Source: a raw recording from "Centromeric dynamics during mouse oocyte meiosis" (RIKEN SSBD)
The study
Confocal time-lapses of mouse oocytes in meiosis, on SUMO, PIAS ligases, Sgo2 and PP2A at centromeres, and on centromeric cohesion. Rec8 is the meiotic cohesin subunit that separase cleaves.

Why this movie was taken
It is one of several recordings of oocytes expressing a dominant-negative PIAS tethered to kinetochores through a Rec8 fragment and CENP-C. Here the fragment is, by its name, non-cleavable (nc; "mut" in the file name); companion movies use the cleavable form. Left panel: fluorescence, maximum projection of 10 planes 2.6 µm apart; green is mNeonGreen on the fusion, magenta is H2B-mCherry (chromosomes). Right panel: transmitted light, middle plane only. The field is 30 µm (0.119 µm per pixel), so only part of the oocyte is seen. 147 frames, about 6.02 min apart, 0 to 879 min; no printed clock, and the meiotic stage at the start is not recorded. Contrast is fixed for this movie, so a weak channel may show mostly background; bleaching is uncorrected. Whole-field jumps are probably microscope re-centring. Four frames are missing and black. The recording was not chosen for what it shows and may be uneventful.

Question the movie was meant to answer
With this non-cleavable fusion expressed, where is the green signal over time, and how do the chromosomes behave during meiosis?

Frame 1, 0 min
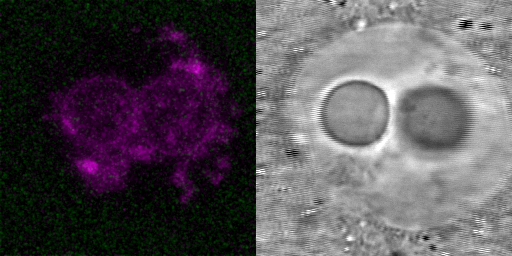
The oocyte is still in prophase I arrest: its nucleus, the germinal vesicle, is intact, with a smooth, round boundary about 25 µm across against the granular cytoplasm and two large nucleolus-like bodies inside. H2B-mCherry shows decondensed chromatin rather than separate bivalents. It wraps thinly around both bodies and extends into the nucleoplasm as looser strands, an arrangement between the dispersed and fully surrounded types known in mouse oocytes. The few brighter clumps are probably pericentromeric heterochromatin.

Normally, when the arrest is lifted, Cdk1 activity breaks down the envelope, chromosomes condense into bivalents and a spindle aligns them. Separase then cleaves Rec8 along the arms so homologues part at anaphase I, while Sgo2–PP2A keeps centromeric Rec8 uncleaved, holding sister chromatids together until meiosis II.

The experiment places a dominant-negative PIAS at kinetochores, through CENP-C, to disturb SUMO ligation locally. Because its Rec8 fragment should resist separase, the fusion is expected to stay there through anaphase I. For now the mNeonGreen channel shows only faint speckle, several times weaker inside the nucleus than in the cytoplasm around it, and no centromeric foci. The fusion is therefore probably dilute and kept out of the nucleus by the intact envelope, although cytoplasmic autofluorescence could give part of this contrast.

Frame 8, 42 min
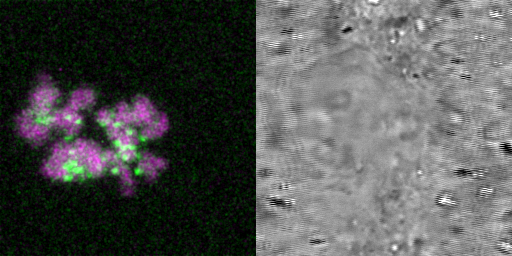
The oocyte has left prophase arrest. By 12 min the nucleolus-like bodies and their H2B-mCherry shells have shrunk, while the nuclear boundary is still discernible and mNeonGreen is still excluded from the nucleus. By 18 min bodies and boundary are both gone and the faint cytoplasmic mNeonGreen reaches the former nuclear area, so the envelope opened in between, as expected when Cdk1 activity rises. The chromatin then condenses from a loose mesh into thick lobes, and by 42 min these form several clumps around a central gap. Single bivalents are still hard to resolve.

The fusion reaches chromosomes within minutes of breakdown: a few faint foci at 18 min, many clear ones by 24 min, brighter and partly clustered by 30 min. Their small size and grouping fit centromeres, which often associate in mouse chromosomes, so the CENP-C part is probably targeting it as designed. A weaker fusion signal also spreads over the whole chromatin and grows until 42 min. It is not H2B-mCherry leaking into the channel, because labelled chromatin gave none before breakdown. The arrival suggests that cytoplasmic fusion gained access when the envelope opened; new synthesis or Cdk1-stimulated CENP-C binding could contribute. No aligned plate has formed.

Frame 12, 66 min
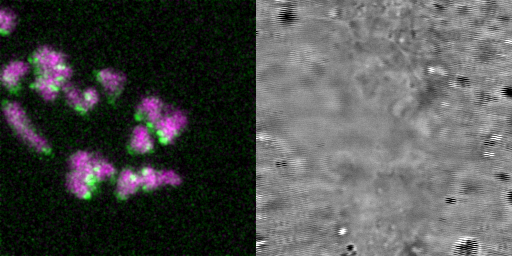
The condensing chromatin has resolved into separate chromosome bodies, probably bivalents and small groups of them, in early prometaphase I. The thick lobes divide from 48 min, and one body at the edge moves away from the rest by 54 min. Between 60 and 66 min the chains break up and the chromosomes open into a loose ring around an empty centre. In other mouse oocytes, microtubules growing from many organizing centres form a ball and push chromosomes to its surface before they gather into a belt. That probably drives this spreading, but microtubules are unlabelled, and the projection hides depth.

The fusion is brightest in foci, which disperse from their early clusters as the chromosomes separate. By 66 min a rod roughly 8 µm long carries a focus at each end, as expected of a bivalent whose telocentric homologues are joined by a distal chiasma. This strengthens the centromere reading. The fusion is not confined there, however: it also lights whole chromosome bodies, including the length of that rod, well above the cytoplasm, with the arm signal at about three-quarters of its 42 min level. Some fusion is probably held on chromatin away from centromeres. Nothing is aligned yet.

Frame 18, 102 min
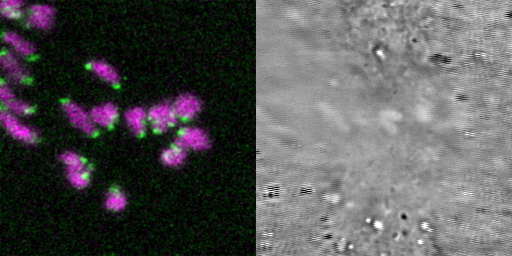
The bivalents are individualising and beginning to adopt a shared orientation, but this is still prometaphase I with no plate. One bivalent splits from its neighbours by 78 min, and the large clump at the opposite side of the ring opens between 90 and 96 min into several parallel rods, many carrying fusion foci at both ends. Like the two or three rods already parallel at 78 min, they suggest homologous centromeres being pulled apart along a common axis, probably that of a developing bipolar spindle.

Elsewhere, compact bivalents keep their foci close together on one flank, often facing the ring's interior. That fits the prometaphase belt known in mouse oocytes, with kinetochores inward and arms outward, before stable bi-orientation. One isolated rod lengthens from about 4 to 6 µm by 90 min, then shortens, so tension may be transient, although tilt in the projection could also explain it.

The fusion is becoming more strictly centromeric. Its signal along the arms falls to about 40% of its 42 min level by 102 min, while H2B-mCherry on the same chromatin does not fall and foci stand out more clearly from the arms. Bleaching alone should not favour foci in this way, so the arm-bound pool is probably being lost or redistributed. This does not yet test resistance to separase.

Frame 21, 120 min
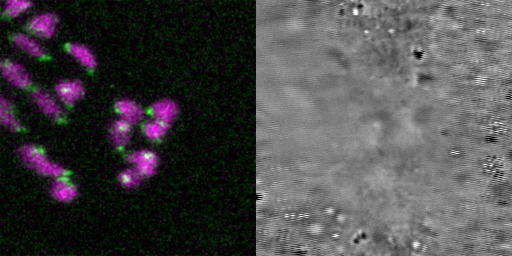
The oocyte remains in prometaphase I, with bivalents in two attachment states. Those in the parallel group stay stretched, with fusion foci at both ends, and the isolated rod lies along the same axis. That rod holds a fairly steady 4 µm or so and approaches the group, closing from about 10 to 6 µm in projection. Persistent bipolar pulling and gathering by a developing spindle probably explain this, although the spindle and its poles are unlabelled.

The bivalents farther away remain mostly compact and rearrange into a tight cluster. A gap opens in their row, mainly between 114 and 120 min, as one neighbour ends up with the stretched group. One clustered bivalent, probably the same throughout, shifts its foci from one flank to opposite sides, suggesting a turn toward bi-orientation. Another still carries its two foci side by side, so it is probably not yet bi-oriented. No plate has formed. The fusion is now mainly in centromeric foci, with only a weak signal left along the arms.

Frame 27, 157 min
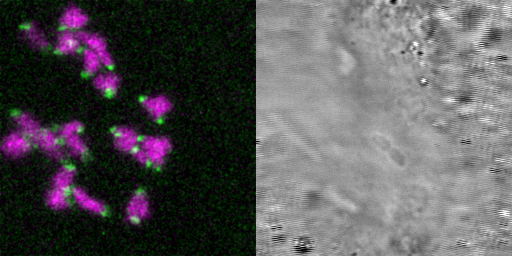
The bivalents remain in prometaphase I and keep rearranging, but now around a chromosome-free centre rather than into a plate. The tight cluster of compact bivalents opens from 126 min. Its members spread along the rim and approach the formerly isolated rod by 132 min, giving an incomplete ring that persists to 157 min despite changing gaps. This weakens the earlier idea that the rod was being gathered into the parallel group.

Several rim bivalents now carry separated fusion foci, at opposite ends or, in one triangular bivalent, at two corners with chromatin bulging outward. A prometaphase belt around an unlabelled spindle would explain this: kinetochores pulled apart along its surface, arms pushed outward. Attachment is probably progressing, but unevenly. The parallel group loses its order between 144 and 157 min, becoming an overlapping clump; spindle rotation, unstable attachments or projection overlap could each contribute.

The fusion remains at centromeres, without clear arm spread. No homologues have visibly separated, so its resistance to separase remains untested.

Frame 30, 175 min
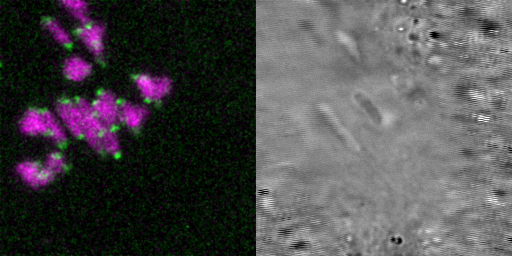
The bivalents are starting to congress: the empty centre of the ring fills as they line up side by side under tension, so biorientation is probably spreading. By 163 min several are drawn into rods about 6–8 µm long on one shared axis, with fusion foci at their ends. By 169 min the outlying bivalent opposite them has crossed a gap of several micrometres to reach these rods, and by 175 min they form a central mass with many foci along its two opposite margins. Transmitted light still resolves two parallel rods in the middle plane, so the mass is probably packed bivalents.

This looks like a forming plate on a bipolar, unlabelled spindle, and suggests the recent disorder was transient. Congression is incomplete: bivalents at one end remain apart, though one lies stretched along the same axis, and the two flanking clumps are poorly ordered. The fusion remains centromeric; homologues have not visibly separated.

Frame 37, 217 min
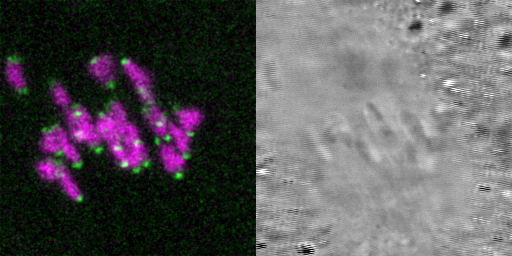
The bivalents are spreading biorientation along a forming plate, still in prometaphase I about 3.3 h after envelope breakdown. From 181 to 193 min the central mass resolves into parallel rods, some about 8 µm long, with fusion foci at both ends. The flanking clumps then join this axis: one, three compact bodies at 187 min, shows a stretched, aligned bivalent by 193 min, while the opposite clump closes its gap with the row. Kinetochore microtubules from opposite poles, unlabelled here, probably pull homologues apart while chiasmata and arm cohesion resist.

Congression lags on one side. The nearer outliers draw in without merging into the row, and one bivalent remains well off toward the presumed pole, although its foci lie at opposite ends. It was at or beyond the field edge, so earlier views may have missed it. Lagging alignment is common at this stage and need not reflect the PIAS fusion. The fusion stays centromeric, and no homologues visibly separate.

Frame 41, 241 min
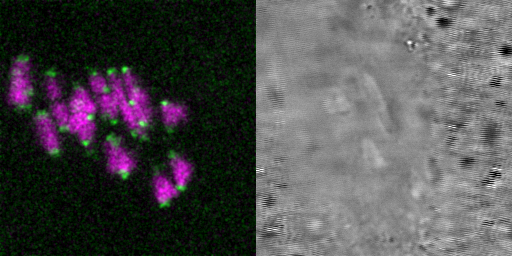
Most bivalents are now bioriented along one shared axis, but they still oscillate or lag along it, so this remains prometaphase I. Bodies overlapping at 217 min open by 229 min into staggered, often end-to-end rods. By 241 min the central rods are drawn into a more compact row, with fusion foci on both margins. Transmitted light resolves one rod about 7 µm long, a bivalent still under tension.

The rounded outlier on one pole side is no longer separate at 241 min and has probably joined the row. On the other side, one bivalent sits apart by 223 min, and a flanking pair lies farther from the row at 241 min than at 229 min. Congression is therefore reversible, and laggards now occupy the opposite side. Unequal pulling or unstable attachments could cause this, though the axis also swings slightly, suggesting a spindle turn.

Even these laggards carry separated foci, so biorientation is running ahead of alignment. The fusion stays centromeric; homologues remain joined.

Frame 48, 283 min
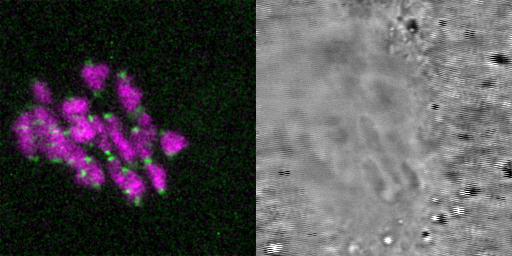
The bivalents remain in prometaphase I: most are bioriented, but they still slide along the shared axis instead of settling into a tight plate. The flanking pair nears the row by 247 min, when one long file shows foci at its ends and middle, and largely joins it by 253 min. By 271 min the middle is packed with parallel rods, some about 7 µm long. Yet one bivalent then lies beyond one margin, back in contact by 277 min, and another stands off toward the opposite presumed pole from 265 min, closer by 277 min but still apart at 283 min. Imbalanced pulling, transient detachment or polar ejection forces could drive such excursions.

At the row's edge, a triangular bivalent keeps its chromatin outward, with two foci facing the row in several frames. This fits attachment at the spindle's surface.

About 4.4 h after envelope breakdown, incomplete alignment is not in itself evidence of a PIAS effect. The fusion stays at centromeric foci, and no homologues visibly separate.

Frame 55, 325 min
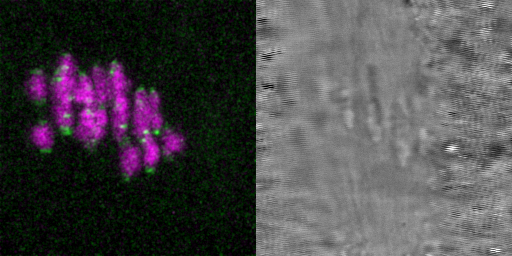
The bivalents are still in prometaphase I, about 5 h after envelope breakdown: one laggard is recovered as others stay off the row, so alignment does not converge. The bivalent standing off toward one presumed pole at 283 min touches a rod at 295, separates at 301 and lies against the rods by 313 min. On the opposite side, one bivalent remains clear of the row at 319 min and lies beside a neighbour at 325 min.

The shared axis turns by some 25–30°, with the rods turning together, as expected if the whole spindle rotates. Transmitted light supports this: from 313 min faint lines run parallel to the rods through granule-poor cytoplasm, probably spindle fibres.

At 325 min two compact bodies sit one above the other at the row's edge. Each seems to carry foci at both ends, so they are probably two bivalents, not parted homologues. The fusion stays centromeric, and anaphase I has not begun.

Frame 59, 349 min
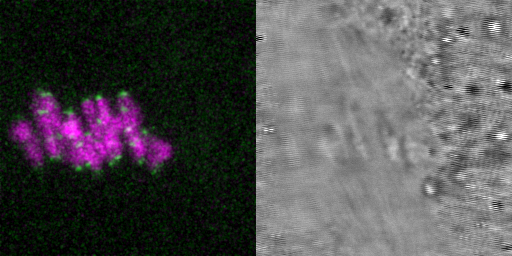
The bivalents are now congressing into a more compact plate, approaching metaphase I about 5.5 h after envelope breakdown. Their projected spread toward the two presumed poles shrinks steadily, from about 15 µm at 325 min to 12 µm at 337 min and 9–10 µm at 349 min, while the width across hardly changes. Balanced kinetochore pulling, perhaps with polar ejection forces, probably drives this. A changing spindle tilt could shorten the projection, but rods and faint fibre-like lines still in the middle plane argue against tilt alone. Convergence is therefore under way, though it may again reverse.

The two compact bodies at the row's edge stay apart through 337 min, then lose their gap as they join the row, which supports two lagging bivalents rather than parted homologues. Fusion foci increasingly line both plate margins, as expected of bioriented centromeres. A few internal foci and uneven edges remain. Homologues have not visibly separated.

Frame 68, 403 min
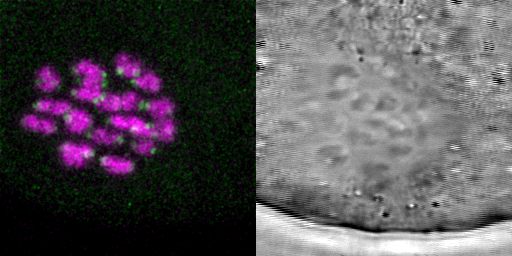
The bivalents do not hold the compact plate. It stays broadly intact through 367 min, then at 373 min one bivalent stands off toward a presumed pole and a cleft divides the row. By 397 min gaps open throughout, and by 403 min some 17–20 bodies lie in a loose disc about 18 by 14 µm. That number fits the 20 bivalents expected better than 40 parted homologues, so this is probably not anaphase I, though overlap limits the count.

The rods also swing together, slowly until 385 min and then faster, ending some 45–60° from their 349 min direction and mostly shortened to 3–5 µm. The spindle is therefore probably rotating and tilting out of the focal plane, opening the plate toward face-on view; real loss of alignment may add to this.

Meanwhile the chromosomes come within about 7 µm of the cortex, after lying at least 10 µm away. Actin-driven spindle migration is likely, although whole-oocyte rolling is possible. The fusion remains in centromeric foci.

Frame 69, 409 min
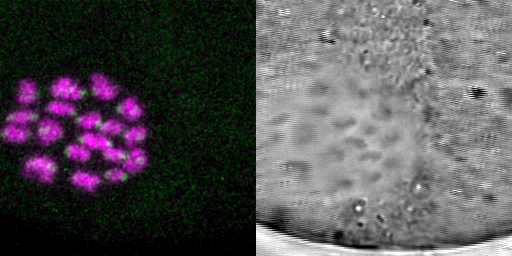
The bivalents are still in meiosis I, and the spindle is probably turning further toward a pole-on view. The bodies separate more cleanly in projection, to about 18, which again fits 20 joined bivalents better than 40 parted homologues. Several rods shorten further, one central rod from about 5 to 4 µm. The array now reaches the edge of view, so its full width, and whether every bivalent is counted, cannot be judged. Two rounded bivalents carry fusion signal over their middle rather than at an end, as expected when a bivalent is seen nearly end-on.

In transmitted light, about 14 bodies now appear together in the middle plane, against roughly ten at 403 min, inside a granule-poor area that is probably the spindle. The bivalents are therefore largely coplanar, so the plate has probably tilted rather than come apart, which weakens the alternative of lost alignment.

The chromosomes stay about 7 µm from the cortex; their shift accompanies the whole field, so no further migration is shown. The fusion remains in centromeric foci, weak in some bivalents.

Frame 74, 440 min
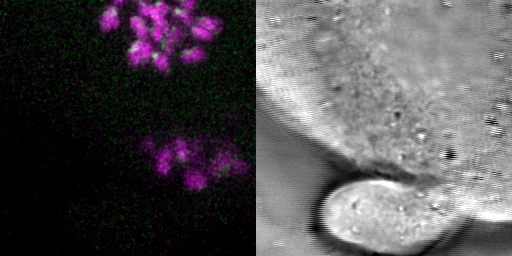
The oocyte enters anaphase I between 427 and 433 min, about 6.9 h after envelope breakdown, so the PIAS fusion has not blocked homologue separation. Just before, many bivalents lengthen again along an axis pointing toward the cortex, with fusion foci at several ends by 427 min; the spindle has probably swung back into the focal plane. At 433 min two sets lie a few micrometres apart, with roughly 30 bodies in view, too many for 20 bivalents. Separase has probably cleaved endogenous arm Rec8. One body, perhaps misaligned beforehand, lies beyond the cortical set.

By 440 min the sets are about 15 µm apart, and the cortex has pushed out a polar body. The dimmer set overlies its neck and near side, so it is probably being expelled; completed abscission is not shown.

Fusion foci persist on both sets at 433 min and stay clear on the oocyte's set at 440 min. That is expected if the fragment resists separase but does not show it: two companion oocytes with the cleavable fragment also keep foci on separated chromosomes. Sgo2–PP2A protection at centromeres or incomplete cleavage could explain retention there.

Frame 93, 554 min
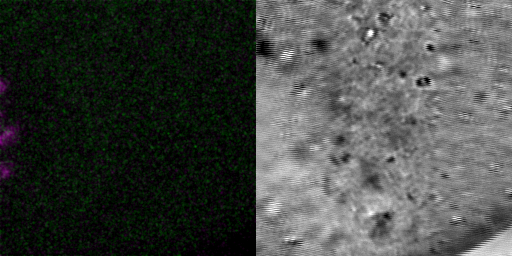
The oocyte completes its chromosome movements of anaphase I and goes into meiosis II without visibly rebuilding a nucleus. By 458 min its retained set has gathered into a cap with fusion foci along the convex margin facing away from the polar body and chromatin trailing behind, as expected when centromeres lead toward the pole. The set packs tightest at about 476–482 min, a crescent about 11 by 6 µm, then loosens from 494 min.

By 518 min the crescent opens into distinct bodies across about 15 µm, more separate still at 536 min. They are probably sister-chromatid dyads, spread by a re-forming, unlabelled spindle as Cdk1 activity rises again. Sister cohesion cannot be judged, because chromatids are unresolved and some bodies lie outside the field; nearly all do by 554 min.

Fusion foci therefore outlast anaphase I and are as clear at 476 min as just before separation, which is compatible with resistance to separase. It is not proof, since cleavable-fragment oocytes also keep some foci at this stage. The foci fade by 518 min and are barely detectable at 536 min. H2B-mCherry dims by about a third over the same time, so depth or bleaching could explain this as well as slow loss.

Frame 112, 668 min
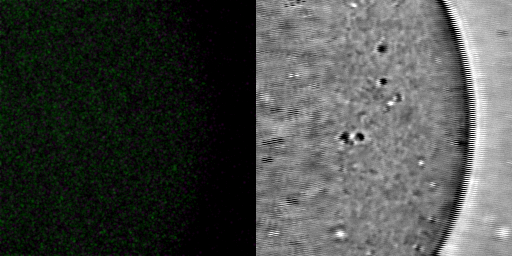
The retained chromosomes cannot be followed here: they sit at the edge of view at 554 min and are gone by 560 min, so the progress of meiosis II and the state of centromeric cohesion are unknown. This is probably a loss of tracking. Cytoplasm and then, from 608 min, cortex on the side away from the chromosomes enter view, as expected if the oocyte shifts or rolls relative to the field. Without exit from meiosis, a mouse oocyte would normally be held at metaphase II by now.

The cortex in view stays smoothly curved, without blebs or fragmentation, and vesicles keep changing position in the cytoplasm, so this region looks intact. The faint mNeonGreen speckle falls off toward and beyond the cell edge, so part of it arises in the cytoplasm, from diffuse fusion or autofluorescence, rather than from detector noise alone. The missing centromeric foci are not evidence that the fusion was lost.

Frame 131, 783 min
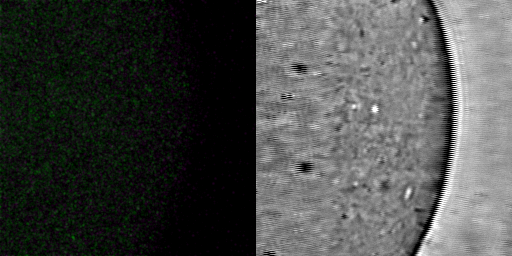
The oocyte shows no meiotic event here, because its retained chromosomes stay out of view; metaphase II alignment, the state of sister cohesion and the fate of the centromeric fusion all remain unknown. Almost 6 h after anaphase I, a normal unfertilized mouse oocyte would be held at metaphase II, with Emi2 restraining the APC/C, but nothing in this region tests whether this one is.

The visible part of the cell still looks healthy: its cortex keeps a smooth curve, without blebs, a furrow or fragmentation. Vesicles change position and grouping so much between views that few can be followed, as expected from cytoplasmic transport, although vesicles leaving the focal plane and small movements of the whole oocyte would look similar. The edge's shift of about 2 µm is within that positional wandering, so it is not evidence of shrinkage. The mNeonGreen speckle still falls off toward the cell edge, with no foci, which adds nothing about the fusion at centromeres.

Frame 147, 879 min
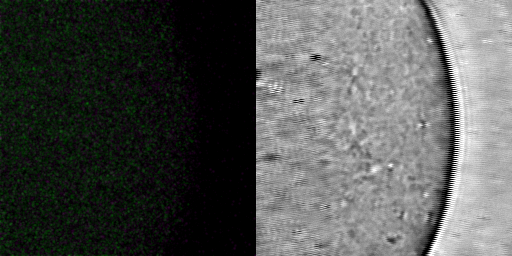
The oocyte shows no meiotic event through the end of the recording, and its chromosomes remain out of view, so metaphase II alignment, sister cohesion and the fate of the centromeric fusion stay unresolved. The visible cortex keeps its smooth curve without a furrow or blebs, consistent with an intact cell.

Much of the apparent vesicle turnover is probably a matter of depth. A small cluster about 10 µm below the cortex and a body about 4 µm below it are seen from 813 to 831 min; the cluster is lost at 837–843 min, when the cortex looks sharper. A similar cluster and body are back at 849–855 min and lost again at 861 min as the cortex sharpens once more, along with spots outside the cell. Vesicles that return to nearly the same depths were probably out of the focal plane rather than transported away.

The movie therefore shows centromeric fusion outlasting a successful anaphase I; it cannot test its effect on meiosis II, nor by itself whether the fragment resisted separase.

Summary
In oocyte meiosis I, kinetochore pulling is resisted by chiasmata and arm cohesin until separase cleaves arm Rec8 and frees the homologues. This oocyte began in prophase arrest with an intact germinal vesicle that excluded the faint mNeonGreen signal. Its nucleolus-like bodies shrank by 12 min, and the envelope was open by 18 min. Chromatin condensed, and the fusion marked centromere-like foci, faintly at 18 min and clearly by 24 min, together with a weaker signal along whole chromosomes that faded over the next hour or two. By 66 min individual chromosome bodies formed a loose ring. Stretched bivalents then became more common, and central packing began around 163–175 min. Alignment remained reversible, reaching a compact plate at 349 min before loosening and turning, probably by spindle rotation. Homologues separated between 427 and 433 min, and a polar body protruded by 440 min. The retained chromosomes gathered into a crescent at 476 min, then opened into distinct bodies by 518–536 min without visibly rebuilding a nucleus, as expected on entry into meiosis II. They were out of view by 560 min; only cytoplasm and apparently intact cortex were followed to 879 min.

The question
The movie answers the question partly. It is clear for meiosis I: the fusion is absent from chromosomes until the envelope opens, then appears at centromere-like sites and, more weakly, over the arms. The arm signal falls to about 40% of its 42 min level by 102 min, leaving mainly centromeric foci throughout congression (157 and 283 min). Homologues still separate (433–440 min), so the fusion does not block anaphase I. Foci persist on the retained chromosomes, clear at 476 min, fade by 518 min and are barely detectable at 536 min. Persistence fits a non-cleavable fragment but does not prove it: two companion oocytes with the cleavable fragment also keep foci after anaphase I, faintly for hours in one of them. Sister cohesion, metaphase II and later fusion localisation are not answered here, because the chromosomes leave view. Effects on timing or alignment cannot be assigned to PIAS from this movie.

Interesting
First, the fusion reaches chromosomes abruptly after envelope breakdown. The earlier nuclear exclusion makes access the likely cause; Cdk1-stimulated CENP-C binding or new synthesis could add to it. It then clears from the arms while centromeric foci stand out more, in this oocyte and in a sibling. Whether the arm pool moves to centromeres or is lost is unknown. Adding a nuclear localisation signal, mutating CENP-C phosphosites, or photobleaching arms with translation blocked would separate these.

Second, many bivalents carry separated foci before they align, and the compact plate of 349 min loosens before anaphase. Biorientation outpacing congression is fairly secure; true plate loss is doubtful, because tilt explains much of it. One body lies beyond the cortical set at 433 min, possibly a misaligned bivalent tolerated by a permissive checkpoint. Finer z-sampling with labelled microtubules and Mad2, against uninjected and cleavable-fusion controls, would test this.

Third, centromeric foci fade between 476 and 536 min, after surviving anaphase I. This could mean slow turnover or altered CENP-C binding, but confidence is low: H2B-mCherry also dims, and a sibling with the same fusion keeps foci for about 8 h after separation, so depth is a likely contributor. Bleaching-corrected, chromosome-tracked imaging in both constructs, with fixed anti-CENP-C staining, would decide.

